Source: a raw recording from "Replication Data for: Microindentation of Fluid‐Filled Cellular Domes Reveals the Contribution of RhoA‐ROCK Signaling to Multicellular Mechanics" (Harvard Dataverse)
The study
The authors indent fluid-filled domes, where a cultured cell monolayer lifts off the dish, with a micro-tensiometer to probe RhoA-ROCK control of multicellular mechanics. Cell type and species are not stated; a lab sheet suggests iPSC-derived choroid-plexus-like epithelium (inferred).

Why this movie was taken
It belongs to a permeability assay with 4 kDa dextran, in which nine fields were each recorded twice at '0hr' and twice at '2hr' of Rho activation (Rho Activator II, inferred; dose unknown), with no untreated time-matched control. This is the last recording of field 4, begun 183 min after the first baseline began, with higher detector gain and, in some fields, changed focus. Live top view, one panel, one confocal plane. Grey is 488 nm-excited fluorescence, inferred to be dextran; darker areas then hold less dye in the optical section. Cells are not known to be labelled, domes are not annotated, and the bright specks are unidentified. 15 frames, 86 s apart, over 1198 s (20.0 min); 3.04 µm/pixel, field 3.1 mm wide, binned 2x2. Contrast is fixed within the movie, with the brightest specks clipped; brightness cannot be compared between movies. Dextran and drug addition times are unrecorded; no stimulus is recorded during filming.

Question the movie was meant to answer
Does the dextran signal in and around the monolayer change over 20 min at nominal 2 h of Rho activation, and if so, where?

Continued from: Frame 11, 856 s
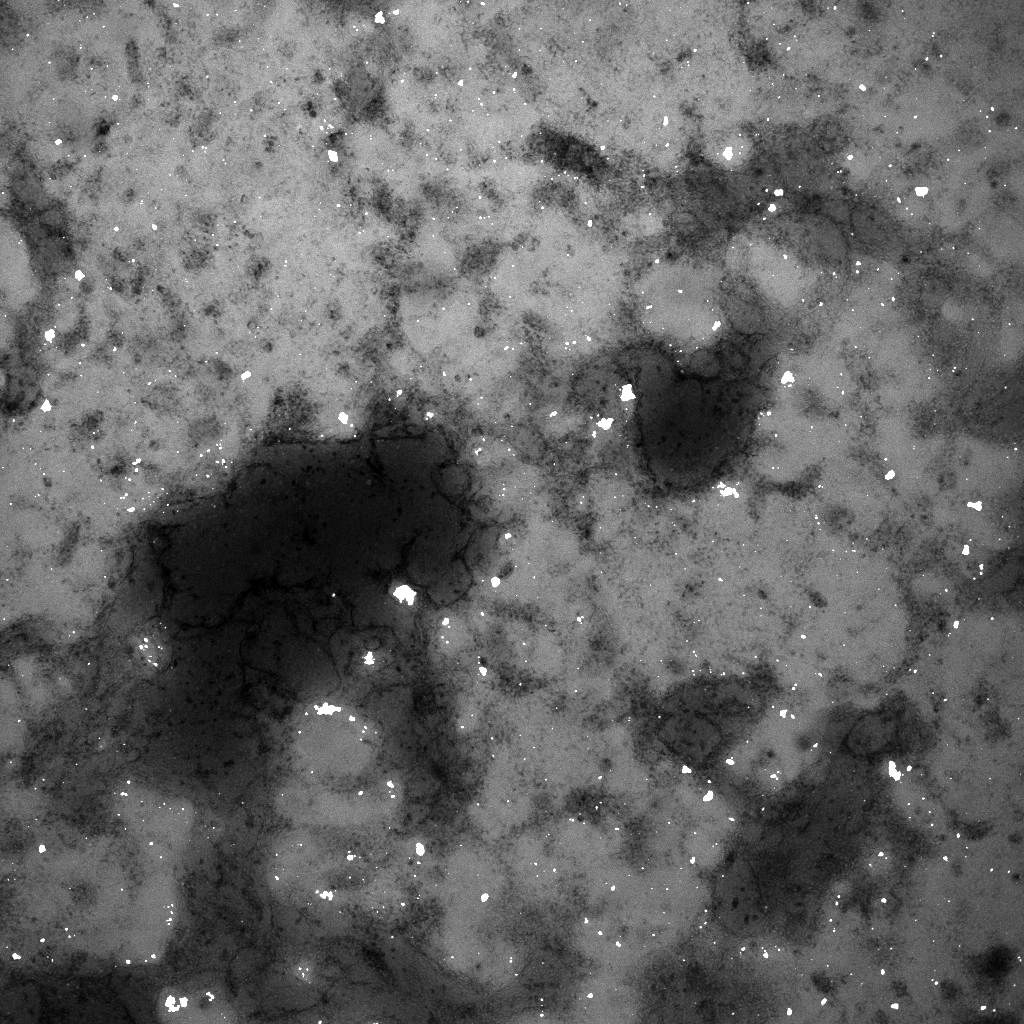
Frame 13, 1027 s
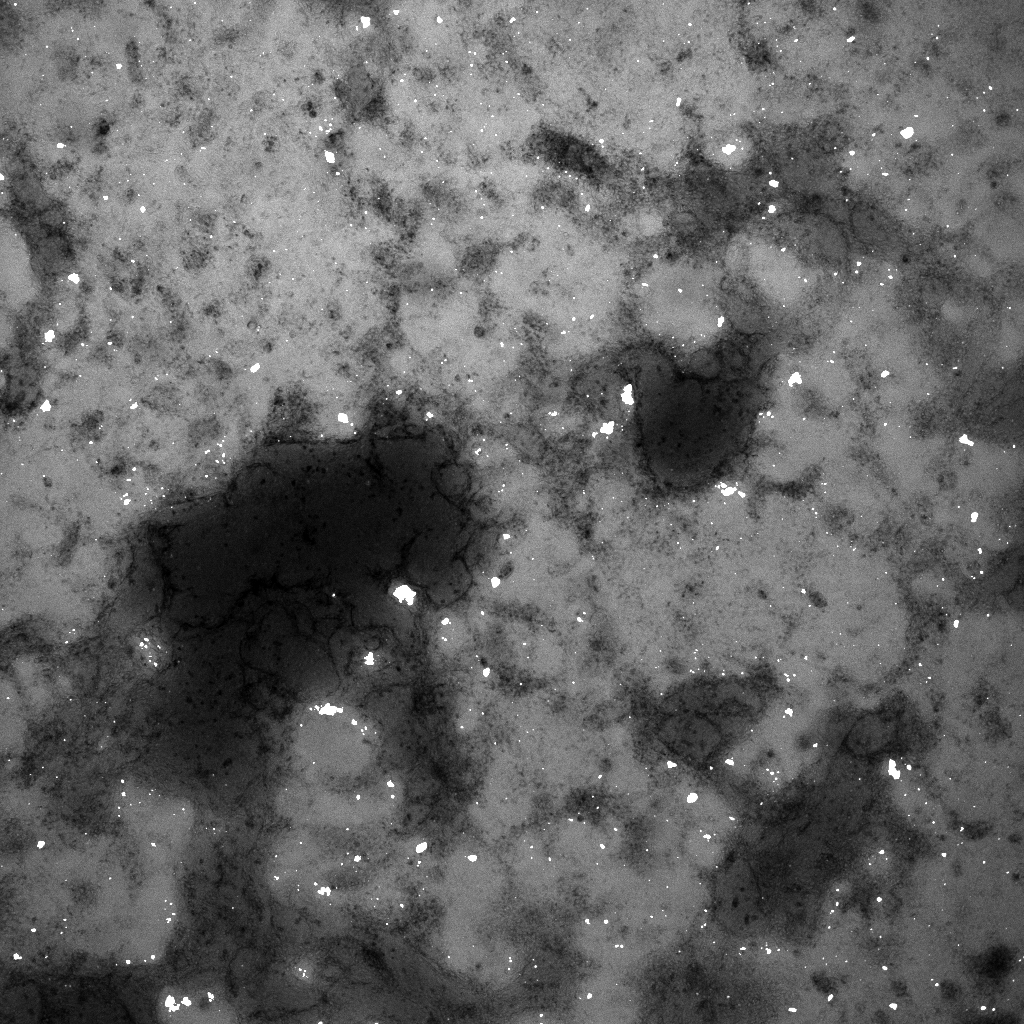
The sheet still keeps most dextran out of both dye-poor regions at about 17 min. Freely diffusing dye could by now have spread about 520 µm, roughly half the larger region's full 1 mm length, yet neither interior visibly brightens; they gain only about 0.2 points in 171 s, to 14.4% and 25.9% of the signal of the dye-rich fluid. The folds also stay put, so RhoA-driven contraction or dome collapse remains unseen. A slow junctional leak or dye-excluding tissue is still possible.

The overlying fluid drifts coherently again, then mostly slows. Three clumps beyond the smaller region move roughly the same way by 140 to 170 µm in the first 86 s; two then cover only about 70 µm, while the third still covers about 140 µm. One in a distant part of the field slows similarly, from about 100 to 40 µm. Broad slowing fits weakening bulk flow better than local trapping. A slower neighbour of the leading clumps probably rides nearer the cells, where drag is greater.

Clumps against the smaller region and in the pockets shift only about 25 µm or less, so they probably remain loosely caught.

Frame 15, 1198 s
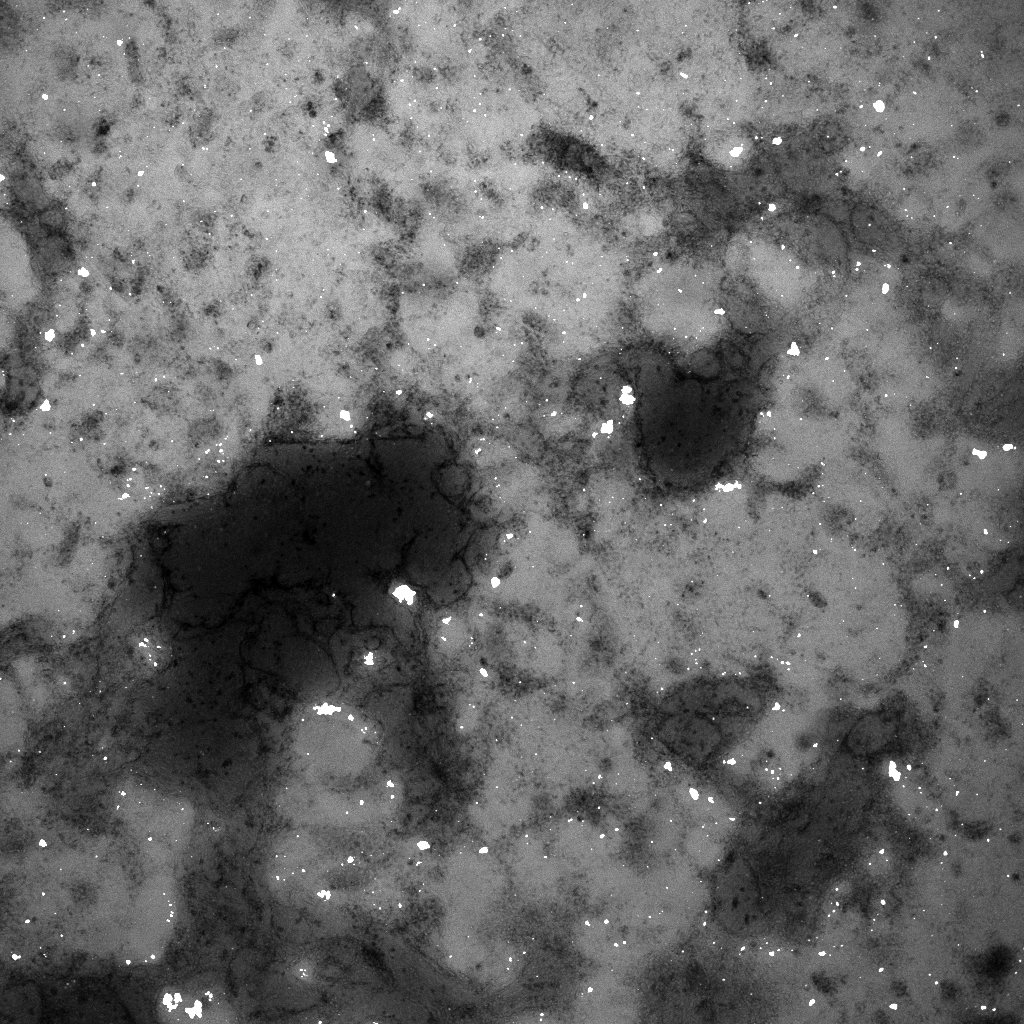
The sheet keeps its dye compartments apart to the end of the 20 min recording. Freely diffusing 4 kDa dextran could have spread about 560 µm by now, yet neither dye-poor region visibly fills and their margins and folds hold their positions. Beneath that stability the interiors have crept up, from about 13.2% to 14.7% and from 24.3% to 26.4% of the signal of the dye-rich fluid. In the larger region the rise is similar from margin to centre, and in the smaller one as well, with no advancing front. That would fit a slow leak spread over the sheet and mixed within, or more stray light reaching the section.

The overlying fluid keeps flowing, so the weakening I inferred at 1027 s was not lasting. Beyond the smaller region, one clump moves about 110 and then 150 µm per 86 s, and another speeds up from 40 to 100 µm, while a third covers about 145 µm and then only 30 µm. The clump on that region's flank shifts about 85 µm, so its attachment was loose. Near the field's edge, an arriving clump draws up beside one that moves only about 30 µm per 86 s.

Rho activation therefore produces no visible fast leak or dome collapse in this window. Without an untreated control, the film cannot assign the slow rise to the drug, or exclude an earlier change or tissue that simply excludes dye.

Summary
The cultured monolayer, probably choroid-plexus-like epithelium, separates fluid compartments by sealing its cells together. In other dome-forming epithelia, pumping drives fluid across the sheet and lifts it [PMC10690596]; RhoA-ROCK contraction can tense and loosen the junctions [PMC7278945]. Here, at nominal 2 h of Rho activation, 4 kDa dextran is unevenly distributed from the start: two regions, about 1 mm and 0.4 mm across, hold little dye and are bordered by dark branching lines, probably folds or cell bodies. By 257 s, free diffusion could have carried dye across the smaller region's radius, and by 428 s across the larger one's core half-width. Neither visibly fills by 1198 s, though both brighten slightly from about 5 min on, and the folds hold their positions, so no dome collapse or large contraction appears. Meanwhile loose clumps move through the surrounding fluid, notably about 380 µm in 86 s before 513 s, coherently at 599 s, then unevenly. Others stay at the regions' margins or in pockets, probably caught on cells, and some later break loose.

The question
The dextran signal keeps its pattern over these 20 min, with the same dye-poor regions, margins and dye-rich pockets, but it is not quite constant. Relative to the dye-rich fluid, the larger core rises from about 13.2% to 14.7% and the smaller region from 24.3% to 26.4%; other dark areas also rise, by about 0.7 to 3.8 percentage points. The rise shows no front moving in from the margins. This movie answers the question partly: it argues against open contact with the dye-rich fluid, but a slow leak, stray light or a small focus change could each explain the rise. Similar brightening, about 0.4 to 0.9 points per 10 min, occurs in a baseline recording of field 5 before Rho activation, against about 0.7 to 2.0 here. The same field 4 areas changed by −0.1 to 1.0 points per 10 min about 23 min earlier. The final recording is thus somewhat faster, but its gain, and in some fields focus, were changed. Without known dextran addition times or a time-matched control, neither the stability nor the rise can be attributed to Rho activation. If the dark regions are dye-excluding tissue, they say little about permeability.

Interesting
The smaller region sits beside round, dye-rich pockets, and the boundaries between them last from 0 to 1198 s; the main dark regions and folds also match those recorded about 23 min earlier. Neighbouring patches of sheet may differ in seal or height. I am sure of the pattern but not its cause; z-stacks with membrane and ZO-1 labels would distinguish domes from folded tissue.

Inside both regions the dye signal falls gradually from margin to centre, roughly twofold, and the larger one grades into intermediate grey on one side. This could reflect a sloping roof, with varying fluid depth in the section, out-of-focus light, or local dye entry. The stable pattern makes slope or out-of-focus light more likely, with low to moderate confidence. Vertical sections and bleaching dye beside each edge, then following recovery, would test this.

Clumps collect at the smaller region's margin and in pockets, some for many minutes: one lies near a pocket's edge until 513 s and then drifts off, one stops in another pocket from 685 s, and one stays beside the region from 770 s. Folds or adhesive cell debris may catch them. Loose holding is fairly likely, its cause uncertain. Viability and mucus stains, plus inert beads, could separate adhesion from slow flow.

